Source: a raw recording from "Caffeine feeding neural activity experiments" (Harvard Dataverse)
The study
Five starved, tethered female Drosophila were imaged in repeated 4-min trials before, during and after drinking sucrose alone (one fly), or sucrose with 8 mg/ml (one fly) or 40 mg/ml caffeine (three flies), to compare neural activity and behaviour. Controls are the pre-feeding trials and the sucrose-only fly.

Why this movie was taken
It is one post-feeding trial of high-caffeine fly 1 (starved 21-23 h) on an air-supported ball, starting 40.2 min after the start of its feeding trial (40 mg/ml caffeine + 8 mg/ml sucrose). Nothing is fed here. All neurons express GCaMP6f and tdTomato. Top left: two-photon cross-section of the cervical connective (axons between brain and nerve cord; paired giant fibres at the dorsal midline), dorsal up (inferred); green GCaMP6f (calcium), magenta tdTomato (anatomy); not motion-corrected. Top right: motion-corrected dF/F, black 0 or less, blue 40%, red 100%, orange 200%, yellow 300%, white 400% or more; F0 from this trial's dim frames; residual motion can mimic signal, mainly at edges. Bottom: synchronised side camera, head right, time-averaged, so steps are not resolved. 243 frames, 0.986 s each (16 scans averaged), 0-239.5 s; 0.48 µm/px across.

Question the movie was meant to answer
Does calcium activity in the connective change during this trial, where and when, and how does it relate to the fly's visible behaviour?

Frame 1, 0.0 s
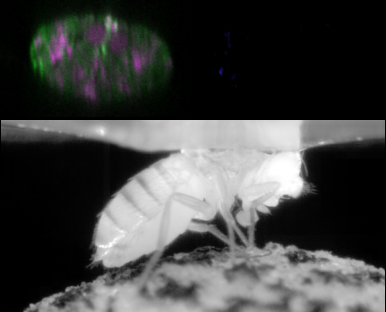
The cervical connective is the bundle through which nearly all traffic between brain and nerve cord passes: descending axons carry commands for walking, grooming and posture, while ascending axons report what the legs and body are doing. The two large round tdTomato-filled profiles at the dorsal midline are the giant fibres, escape-command axons whose great diameter speeds conduction; the finer axons pack around them. When an axon fires, voltage-gated channels admit calcium and GCaMP6f brightens, lagging and smoothing the spikes, while tdTomato marks anatomy regardless of activity.

The trial asks whether this traffic changes some 40 minutes after a large caffeine dose. Caffeine could act by blocking phosphodiesterases, raising cAMP, or by releasing calcium from ryanodine-receptor stores, both known from other work; one trial cannot separate these from the effects of sugar, satiety or time.

At the outset the connective is quiet. Calcium sits near this trial's own baseline, with only faint rises in a few axons on one side, weak enough to be noise or residual motion. The giant fibres show no rise. The fly stands with its legs on the ball, their sharp outlines in a one-second average indicating little movement, so low traffic matches a resting posture.

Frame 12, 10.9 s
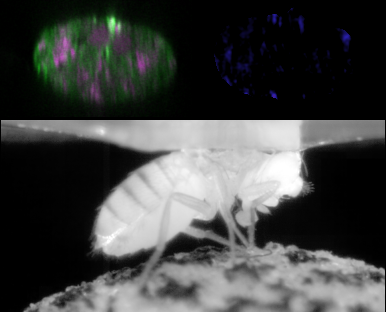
A small set of axons in the connective has become slightly more active while the fly shifts posture rather than walks. Calcium rises weakly, around 40% above baseline or less, in scattered axons on both sides. The clearest groups lie dorsally near the midline, where the raw GCaMP6f signal also brightens just above the giant fibres, and at one dorsolateral margin, where the rise first shows at about 6 s and strengthens by 11 s. The giant fibres themselves stay dark, so nothing suggests an escape command.

The abdomen sinks slightly for four seconds, then lifts away from the ball, with its sharpest jump in the last second; the middle legs shift slightly with their feet still on the ball. Mean calcium about doubles in that same second, though it remains under 2% above baseline. The activity could be descending drive to abdominal muscles or ascending reports of the new posture; calcium alone cannot give the direction of traffic. The jump also displaces the connective by about 2 µm, so both the rim signals and the dorsal midline rise, which lies at the edge, may partly be motion.

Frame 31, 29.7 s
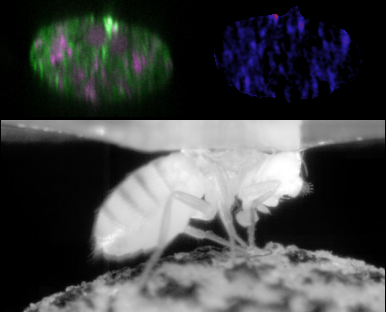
The connective moves from sparse activity to a weak, widespread calcium rise while the fly stays standing. After a lull at about 12-17 s, small dF/F increases spread through lateral and ventral axon territories on both sides, unevenly: stronger near 24 s, weaker near 27 s, and broadest at 30 s, though still mostly around 40%. The giant fibres show no clear rise.

The fly does not walk, so locomotion does not explain the change. The abdomen continues to lift until about 19 s, dips and recovers within about a second at 25 s, then lowers by the end. The sharp dip leaves mean calcium unchanged, so abdominal movement alone does not drive this traffic. A low-level change in arousal or posture-related traffic could recruit many axons at once. The tdTomato signal stays steady, which makes a large change in the sampled plane less likely; a link to caffeine cannot be inferred.

Two dorsal sites near the midline flare toward 100% at about 20 s, just after the arista twitches. They then weaken but persist, one of them at roughly 60%, so they are not merely a brief flash, although both lie at the edge.

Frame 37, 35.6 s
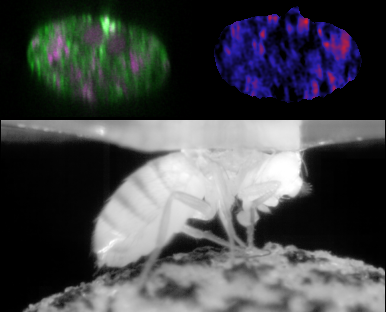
The connective steps up from scattered low activity to a broad bilateral calcium rise as the fly makes its largest movement so far. Calcium creeps up only slightly until about 33 s. Then a dorsolateral axon group on one side strengthens and ventrolateral groups join it at 34.6 s; by 35.6 s several approach 100% dF/F, with smaller hot spots on the opposite side. The giant fibres still show no clear rise, so this is not evident escape signalling.

In the last second the abdomen drops sharply toward the ball, all visible legs shift, and the ball itself is displaced slightly: a whole-body adjustment or push with the feet still on the ball. Mean calcium edges up from 0.13 to 0.16 before that second and reaches 0.26 during it. The onset therefore leads, and GCaMP6f lags spiking, so some axons probably carry descending commands for the adjustment or a general rise in arousal. The larger step coincides with the movement and could include ascending reports of it.

The connective scarcely shifts in that second and tdTomato shows no matching brightening, while the interior groups build over successive seconds, favouring real calcium entry.

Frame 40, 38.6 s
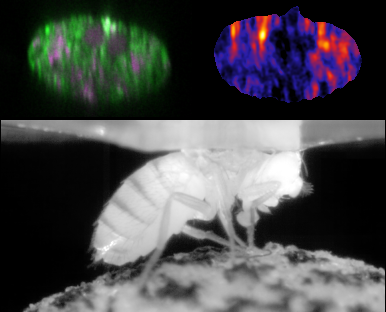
The rise now builds into a strong, sustained recruitment of selected axons on both sides of the connective, while the fly does not walk. At 36.6 s a dorsolateral group joins on the previously weaker side. It and a more medial dorsal group climb, the medial one reaching about 300% dF/F by 38.6 s. On the other side, active axons expand from dorsal to ventrolateral, many at 100-200%. Some dorsal groups lie at roughly mirror positions across the midline, suggesting left and right homologues driven together.

The giant fibres and central connective stay near baseline, and tdTomato changes by only a few percent, so this is real, selective calcium entry rather than motion. Because GCaMP6f decays within about a second or so, a continuing climb implies firing that is sustained or increasing.

The climb accelerates in the three seconds after the body adjustment at 35.6 s, while the abdomen eases up only slightly and the legs stay on the ball. A brief adjustment should give brief feedback, and in other recordings ascending axons mostly encode behavioural states, with no clear joint-angle coding (PMC10076225). A shared change in state that began around the movement is therefore plausible; whether caffeine causes it remains untested.

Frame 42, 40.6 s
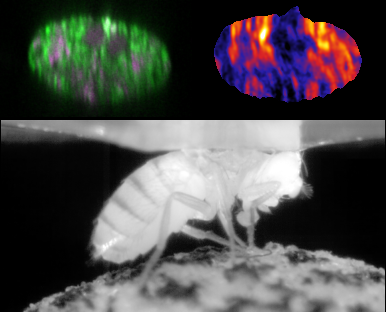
The recruitment intensifies and fills in, turning separate active axon groups into broad territories on both sides of the connective. The dorsal group near the midline that led the climb reaches about 400% dF/F. On the opposite side, calcium at 100-300% now joins dorsal axons to ventrolateral ones almost continuously. Ventral groups on the previously weaker side rise toward 100%. The giant fibres and the tissue around them rise only weakly, so the excitation is not yet global.

The fly makes only small adjustments while calcium climbs through 39.6 s; by 40.6 s the abdomen tip lifts slightly and blurs, with the feet still on the ball. Calcium keeps growing for five seconds after the brief body adjustment at 35.6 s, which argues against feedback from it as the sole cause.

Recruitment has no simple direction. On the weaker side dorsal groups pass 50% about two seconds before ventral ones, but on the other side ventrolateral axons are among the first and dorsal and ventral groups rise together. Separate groups joining a shared or neuromodulatory drive would fit. Alternatively, release from internal stores, which caffeine can promote, could add to the climb without matching spikes, so sustained firing is less certain than I implied earlier.

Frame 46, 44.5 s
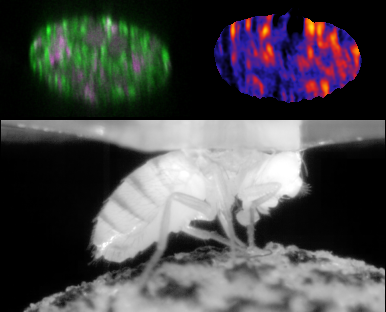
The recruited axons reach a broad peak at about 42.6 s and then begin to quieten, at different times in different groups. The medial dorsal group that led the climb is already falling from its peak of about 400% at 40.6 s, to about 200% by 44.5 s. The opposite side keeps filling until 42.6 s, when a ventrolateral group newly reaches 200-300% and weak calcium enters parts of the ventral midline. After that, most diffuse signal there drops toward 40-100% within two seconds, leaving separate hot spots dorsally, laterally and ventrally. The giant fibres rise late and weakly, to about 40-50%, which could be spillover from their bright neighbours and shows no escape.

This staggered fading suggests that a shared drive is waning while some axons keep firing; calcium clearance smooths the fall, and store release remains possible. tdTomato changes little, so motion is unlikely to explain it.

The fly does not walk, but it is not still: the foreleg segments shift from 41.6 s and the arista flicks, most strongly at 44.5 s. Some of the traffic near the peak could command or report these small movements, although most of the climb came before them. The episode's brevity argues against a steady, caffeine-driven elevation.

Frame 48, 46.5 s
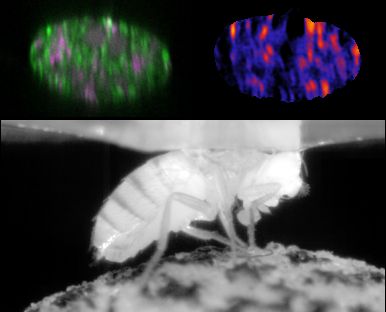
The broad recruitment keeps draining away, leaving a small set of axons active on both sides of the connective. Across the more strongly recruited side, the diffuse lateral calcium falls from about 100% dF/F toward 40%, with most of the loss by 45.5 s, while the opposite flank approaches baseline. A ventrolateral group, dorsal groups on both sides and a site at one lateral margin still hold roughly 100-200%, though the marginal one could be partly motion.

These groups fade proportionally less than the territory between them, so they are probably still firing at a reduced rate. Four seconds after the peak, GCaMP6f decay alone should have erased most of the signal, although slow calcium clearance from heavily loaded axons could also prolong it. The giant fibres keep only a weak signal, about 40%.

The fly keeps its feet on the ball while the arista settles and the foreleg and middle-leg segments continue a slight shift. Traffic thus falls while small leg movements are still under way, which fits a waning internal drive better than feedback from the legs.

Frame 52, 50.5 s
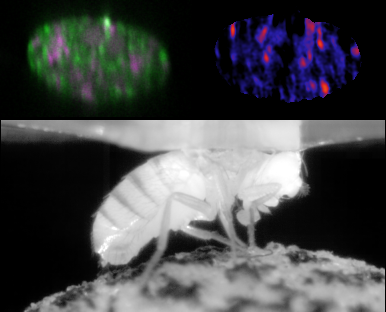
The connective returns toward rest in steps rather than one smooth decline, with the same few axon groups holding on longest. Calcium barely falls between 46.5 and 48.5 s, then drops quickly at 49.5 s and again by 50.5 s. A dorsolateral and a medial group on one side, and dorsal, medial and ventrolateral groups on the other, still hold about 100% dF/F, while most surrounding axons lie at or below 40%. The giant fibres hold a weak signal of about 35-40%, fading more slowly than most axons.

Passive GCaMP6f decay should not pause for two seconds, so the persistent axons were probably still being driven before that input weakened. This makes slow clearance alone less likely, although continued store release could look similar.

The abdomen tip sinks slightly toward the ball at about 48.5 s, just before the sharper fall, while the legs stay planted. Fading drive to posture muscles could link the two, but one coincidence cannot show cause. The connective shifts only by the second drop, at 50.5 s, so the size of that step is less certain than the first.

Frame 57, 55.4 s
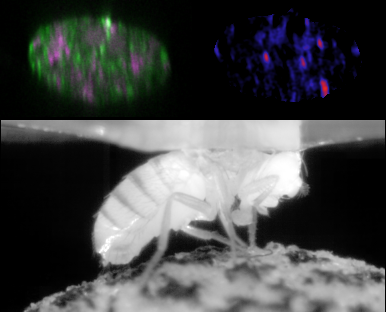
The connective settles close to rest, leaving a few axon groups that outlast the episode. Diffuse lateral and ventral calcium thins out over about five seconds, and the dorsolateral group on the more weakly recruited side fades by 53.4 s. Four sites persist: a medial pair at nearly mirror positions across the midline, plus a dorsal and a ventrolateral group on one side. The ventrolateral group stays just above 100% dF/F while its neighbours fall, so it is probably firing tonically, although slow clearance or, near this margin, residual motion could contribute.

Weak signal, about 25-30%, also lingers at the giant fibres, now above the average for the connective. Their dim GCaMP6f makes spillover from neighbours plausible, and calcium should clear slowly from such wide axons, so it is not evidence of escape firing.

The foreleg segments below the head shift gradually, while the fly's stance and abdomen hold. Surviving axons could carry that small adjustment or tonic posture signals, but traffic overall falls as the foreleg moves.

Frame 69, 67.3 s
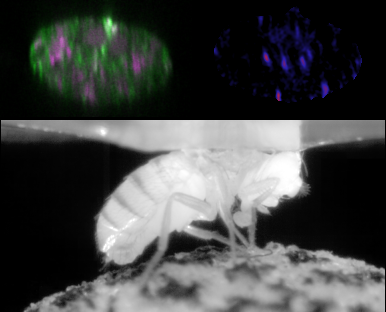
The connective stays near rest overall, but the axons carrying the remaining traffic change. A dorsal group fades by about 61 s, and the ventrolateral group declines gradually from above 100% dF/F to well below it. That ten-second decline is far slower than GCaMP6f decay, supporting my earlier guess of tonic firing, now weakening, though slow calcium handling could contribute. The medial pair persists, one side fading somewhat.

Meanwhile a midline group between the pair appears weakly at about 61 s and strengthens, and a ventral group on the opposite side from the ventrolateral one rises from 63 s to about 100% by 67 s. Both build while their surroundings quieten, suggesting separate inputs rather than a shared surge. The ventral group lies at the rim, so motion may contribute.

The abdomen draws slowly forward, its tip retracting while its underside stays at the same height. At 64-65 s the arista flicks and a foreleg segment below the head jerks briefly, without walking. The connective as a whole does not answer this movement. The new axons could command or report it, but the midline group was already rising; timing alone cannot say which.

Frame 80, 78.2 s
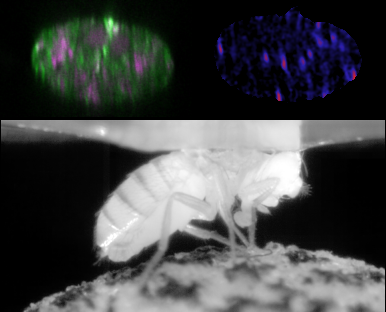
A new, one-sided group of axons is slowly recruited while the medial axons stay steadily active and the fly stands still. On the side where the ventrolateral group continues to fade, a dorsolateral group appears weakly at about 71 s. By 78 s neighbouring dorsal groups have joined it, approaching 100% dF/F. Unlike the 35-43 s surge, this rise lacks a clear partner across the midline, so it looks less like a shared arousal drive and more like a lateralised command or sensory report.

The medial pair and the midline group between them hold for over ten seconds, as does the ventral group at or above 100%, fitting tonic firing. The ventral group's stability makes my earlier motion concern less likely, though not excluded. The lateral margins are less reliable: one flickers and the other strengthens as the connective shifts.

The giant fibres show no clear rise. The abdomen tip lifts slightly while the legs remain planted, so posture-related traffic is possible, but its direction remains unknown.

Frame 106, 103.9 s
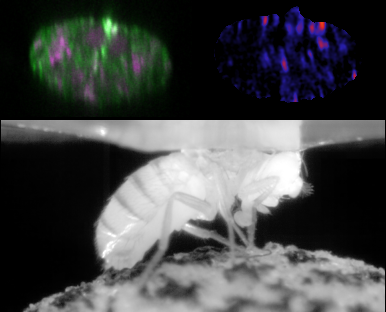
The one-sided dorsolateral group builds and is then held, without recruiting the rest of the connective. By 82 s an inner group and a dorsal-rim group stand out. From 86 s the rim fills and the two merge into one territory, reaching about 150% dF/F at 91 s; by 104 s it eases to roughly 120% and separates again. A change this slow outlasts GCaMP6f kinetics, suggesting prolonged firing, though store release could contribute. The interior part makes rim motion an unlikely sole cause. With no matching partner across the midline, it still looks lateralised rather than a general caffeine-like elevation.

The ventral group holds until 87 s, then fades by 91 s, so its apparent tonic activity was finite. The medial axons weaken but persist. By 104 s a dorsal group on the opposite side and weak ventral midline signal appear.

The abdomen repeatedly lifts slowly and falls abruptly: it drops at 82 s, climbs again until 89 s, drops at 91 s, then sinks onto or close to the ball at 100-103 s, with the legs planted. The drop at 91 s is as large as the one at 35.6 s, yet overall calcium hardly changes, so abdominal feedback alone does not drive broad traffic. The rim began filling before that drop, during the second lift, so it could be related to holding the abdomen up, but it outlasts the lowering.

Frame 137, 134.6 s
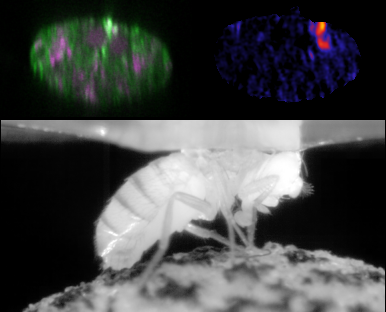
The connective gradually narrows its traffic toward one dominant axon territory, as the one-sided dorsolateral group re-engages while other sites come and go. Most medial axons lose their distinct signal by about 109-120 s and the opposite dorsal group by 119 s, but one medial site on the dorsolateral group's side holds near 60% throughout. The ventral group that faded at 91 s returns near 100% at 114-124 s, as does a site at one lateral margin, and both are weak by 134 s. The dorsolateral group wavers until 119 s; its rim and inner parts then merge and climb, the rim to about 200-300% dF/F and the inner part to about 100%. The weakening by 104 s was therefore a lull, not the end of its activity.

The giant fibres stay near baseline, and the fly holds its lowered abdomen and planted legs nearly motionless. Movement feedback is thus an unlikely driver. Tonic descending drive, a steady one-sided load or contact signal, or visceral input could explain it; since the group was active before the abdomen came to rest near the ball, contact alone does not. Opposing trends between neighbours argue against a uniform caffeine effect, though local store release remains possible.

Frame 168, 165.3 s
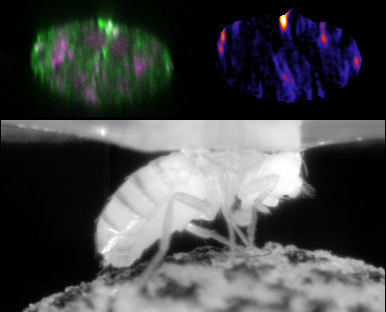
The connective holds one sustained signal for about 20 seconds, then redistributes its traffic as the fly becomes slightly active. Through 155 s the one-sided dorsolateral axons stay nearly constant, with the rim at about 200-300% dF/F and the inner part near 100%, while the fly stays still. Such a plateau fits tonic firing, although maintained store release is possible.

A dorsal-midline group, just above one giant fibre, then fires in two pulses, each together with a site at the lateral margin of the same side. The first, at 158-160 s, exceeds 200% and subsides by 162 s while the dorsolateral axons are still active. Their signal falls from about 161 s, before the second and larger pulse, which reaches about 400% by 165 s with both lateral margins above 100% and a stronger ventral midline band. The giant fibres stay dark.

No clear movement accompanies the first pulse or the onset of the second; at 165 s the abdomen tip lifts slightly and the arista shifts, with the legs planted. Early recruitment could be descending drive, with feedback added later. The raw GCaMP6f signal at the midline site brightens about fourfold while the connective shifts little, so motion is unlikely to account for it. The lost dorsolateral signal could reflect withdrawn drive, but it began to fade between the pulses.

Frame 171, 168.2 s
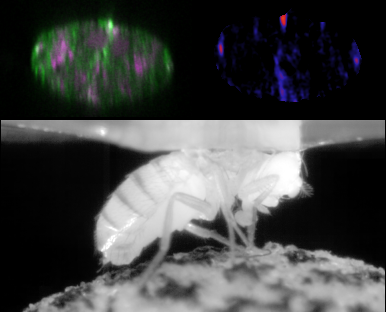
The brief recruitment ends within about three seconds, and the connective falls back toward rest with a few medial and marginal axons still active. The dorsal-midline group stays near its peak at 166 s, then drops to about 200% dF/F at 167 s and just above 100% at 168 s. Roughly halving each second is close to GCaMP6f clearance, so its firing probably stopped or fell sharply around 166 s. What remained of the one-sided dorsolateral group fades to near baseline, ending the traffic that had dominated since about 120 s.

The ventral-midline band loses its diffuse surroundings but holds weakly as a narrower strip, suggesting continued low firing. Both lateral margins weaken, though motion leaves them uncertain. The giant fibres stay dark.

The abdomen tip lifts slightly further and a foreleg segment below the head shifts before settling by 167-168 s. Traffic thus falls as this small adjustment finishes, fitting a transient posture command or its feedback rather than a command to hold the new position.

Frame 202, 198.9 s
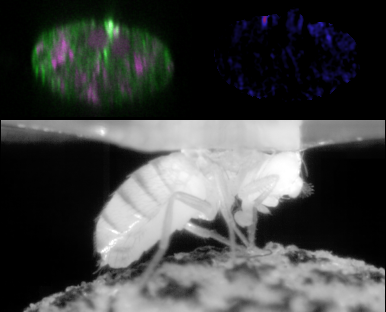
The connective returns to its quietest state since early in the trial and largely stays there for about 25 seconds, even as the fly makes one of its clearest appendage movements. The dorsal-midline group is near baseline by 173 s, a weak flare at one lateral margin passes at about 172 s, and by 178 s only a thin, weak strip at the ventral midline is left. The giant fibres remain dark.

At 172-173 s the foreleg segments shift, at 175-176 s the arista flicks more strongly than at any earlier point, and the abdomen lifts and dips before slowly sinking; the feet stay on the ball. Calcium averages only a few percent above baseline throughout. Small head and leg movements therefore need little visible traffic in this plane, or use axons too few or too brief to show here.

From about 180 s one flank shows a faint rise, mostly at or below 40% dF/F, which shifts toward its dorsolateral part. By 199 s one small dorsal-rim site on the opposite side nears 100%. These weak signals could be low-rate firing, but residual motion or a slight change of sampled plane is equally likely.

Caffeine, if still acting, is not keeping these axons continuously surging. However, F0 comes from this same trial, so a uniformly raised calcium level would be invisible.

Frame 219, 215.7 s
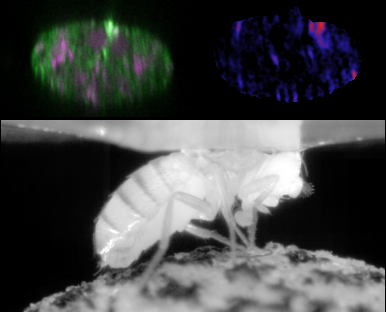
The connective begins to leave its quiet state, re-engaging a one-sided dorsolateral axon territory while the fly stays still. Until about 208 s, calcium remains near baseline apart from faint signal on that flank and the small opposite dorsal-rim site. The re-engagement is gradual: the dorsolateral rim creeps up to about 40% dF/F by 208 s, then accelerates. By 213 s it reaches roughly 100% at the rim, with a weaker inward extension that persists at 216 s. Its slow build over many seconds and its reach into the interior favour real calcium entry, probably renewed firing, over rim motion alone.

A medial site and narrow ventral-midline strips also rise weakly, mostly below 100%, while the opposite dorsal-rim site fades after 213 s. This is selective rather than a repeat of the 35-43 s surge, and the giant fibres stay dark. tdTomato is steady, so a change of sampled plane is not evident, though the spot at the lateral margin could still be partly motion.

The abdomen and legs hold their positions, so visible movement cannot explain the onset; subthreshold motor drive, tonic sensory input or an internal signal remain possible.

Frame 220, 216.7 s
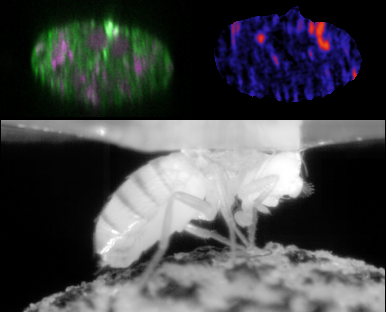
The connective's renewed activity strengthens abruptly and stops being one-sided. Within a second, the dorsolateral axons climb from about 100% dF/F or less to roughly 150%. Their inner part gains most and is now as active as the rim, which makes rim motion a poor explanation. A compact dorsal group on the opposite side, near baseline a second earlier, jumps above 100% at roughly the mirror position of that inner part. The medial axons also form a weaker near-mirror pair, so left and right homologues are probably receiving a shared drive. My description of this episode as one-sided now holds only for its onset.

A faint rise, mostly 40% or less, also spreads through much of the connective. It could be low-rate recruitment, but a slight change of sampled plane would look similar. The giant fibres show no clear rise.

The fly's legs and abdomen stay still, so feedback from visible movement is unlikely. A descending command or arousal signal preceding movement is possible.

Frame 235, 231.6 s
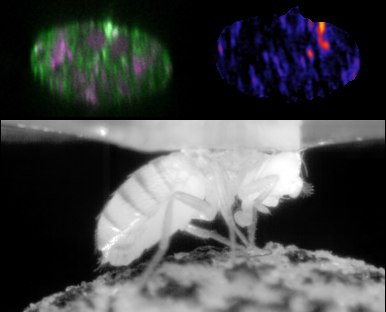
The connective drops back from its brief bilateral burst to a sustained, mainly one-sided pattern while the fly keeps standing. The dorsolateral axons hold for the full 15 seconds, at about 200-250% dF/F at the rim and 130-160% in the interior, outlasting GCaMP6f decay and so probably firing tonically, though maintained store release could look similar. Their apparent mirror partner is nearly gone by 220 s and returns only faintly, so the shared left-right drive I proposed was at most momentary.

Other axons take turns. The opposite dorsal-rim site rises to about 200% by 220 s and fades after 227 s. The dorsal-midline group flares to about 400% near 227 s, again together with the lateral margin of the same side, and is gone by 232 s. The connective barely shifts and the raw GCaMP6f signal at the midline site brightens almost fivefold, so this flare is probably real firing by a recurring set of axons. An interior medial group beside the dorsolateral one also climbs from below 100% to about 150%, while its opposite counterpart weakens. The giant fibres stay dark.

The abdomen draws slightly up and forward only by about 230 s, with the legs planted, so this movement cannot have started the sustained activity or the midline flare.

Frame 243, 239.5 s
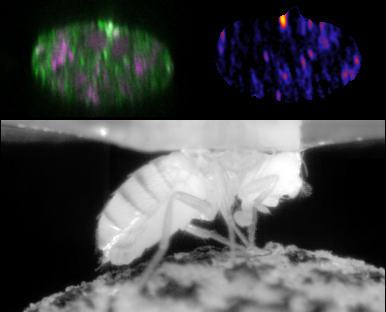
The connective ends the trial by switching traffic again: the one-sided dorsolateral axons weaken and a dorsal-midline group fires up. The dorsolateral rim holds until about 235 s, is already down by a third at 236.5 s, and by 239.5 s the group is at or below 100% dF/F. The dorsal-midline group, near one giant fibre, then jumps from near baseline to about 400% at 237.5 s, together with the lateral margin of its side, stays high at 238.5 s and eases. The giant fibres stay dark.

A similar exchange occurred near 161-165 s, and both times the dorsolateral fall began before the large midline pulse, so the midline axons probably do not silence the dorsolateral ones. The 227 s flare left the dorsolateral axons active, so the two groups are not strictly exclusive.

The arista shifts at 239.5 s, two seconds after the flare began, while the legs stay planted, so descending drive to the head or body is possible. The raw GCaMP6f signal brightens about fourfold with little shift of the connective, which makes motion an unlikely cause.

Interior medial axons persist near 100% on both sides, probably tonic. Activity therefore came in selective episodes in a standing fly; this trial alone cannot assign them to caffeine.

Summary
The cervical connective carries descending commands from the brain and ascending reports from the body; GCaMP6f reports calcium in its axons, an indirect sign of firing. Early in the trial (0-33 s), traffic is sparse and weak. A broad bilateral surge begins at 34-36 s, around a brief whole-body adjustment, peaks at 42.6 s and drains in steps by about 55 s, leaving selected axons active. Medial, midline and ventral groups carry the remaining traffic around 67 s.

A one-sided dorsolateral territory rises at 71-91 s, lulls, and holds a plateau from about 125 to 160 s. Dorsal-midline pulses at 158-160 and 163-168 s, the second with a ventral-midline band, accompany and then outlast its fall. Near-rest follows until about 208 s. The dorsolateral axons then re-engage, with a momentary bilateral burst at 217 s, and weaken from about 235 s, before the dorsal-midline group flares again. The giant fibres show at most a weak, late rise (40-50% at 44.5 s), possibly spillover. The fly never walks; it makes abdominal, leg and arista adjustments.

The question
The movie answers this partly. Calcium clearly changes: mean dF/F across the connective reaches about 0.9 at 42.6 s, against nearly zero at 0 s and about 0.02 at 177 s. The interior signals, their build-up over seconds and the nearly steady tdTomato make motion an unlikely main cause.

The link to behaviour is mixed. The surge is not independent of movement: at 35.6 s the abdomen drops, the legs shift and the ball is displaced, the largest movement of the trial, and calcium climbs steeply afterwards. It had already begun to rise a second or two earlier, however, and an equally large abdominal drop at 91 s brought no surge. The plateau and late re-engagement occur in a nearly still fly, while the strongest arista flick (175 s) falls in the quietest period. One-second averaging hides fast movements and exact order.

Other trials give scale. In an unfed fly (low-caffeine fly 1), mean dF/F follows bouts of leg movement and peaks near 0.4; in this same fly 14 min after feeding, while it walked and moved its legs, it peaked near 0.2. The surge here is about twice the larger value without walking. Each trial has its own F0 and these are single trials, so this is suggestive of a caffeine-related or post-feeding state, not proof; calcium also cannot show traffic direction.

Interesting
The surge recruits much of the connective for about ten seconds in a standing fly. It has no consistent dorsal-to-ventral order: dorsal axons lead on one side only. It could be arousal or neuromodulation triggered with the body adjustment, or store release amplifying it. Caffeine's wake-promoting effect in flies needs dopamine and not the known adenosine receptor (PMC4751479), so dopaminergic drive is one candidate. I am confident in the pattern, not the cause. Faster imaging, repeated trials, sucrose controls and ryanodine-receptor knockdown would help.

A dorsal-midline site and the lateral margin of the same side flare together four times (158, 165, 227 and 238 s). Their co-activity, the raw brightening and the small shifts make motion unlikely, so they may be axons sharing an input. The dorsolateral group on the other side weakens around two of these flares but starts to fall before the large midline pulse, and it ignores the 227 s flare, so switching between the two is doubtful. Silencing identified lines could test it.

Medial near-mirror sites and a ventral site active at 67.3 s are active again in apparently the same places at 239.5 s. They may be specific axons with recurrent tonic roles. I am moderately confident they are the same sites, less so the same cells. Sparse driver lines, with separate labelling of ascending and descending neurons, could identify them.

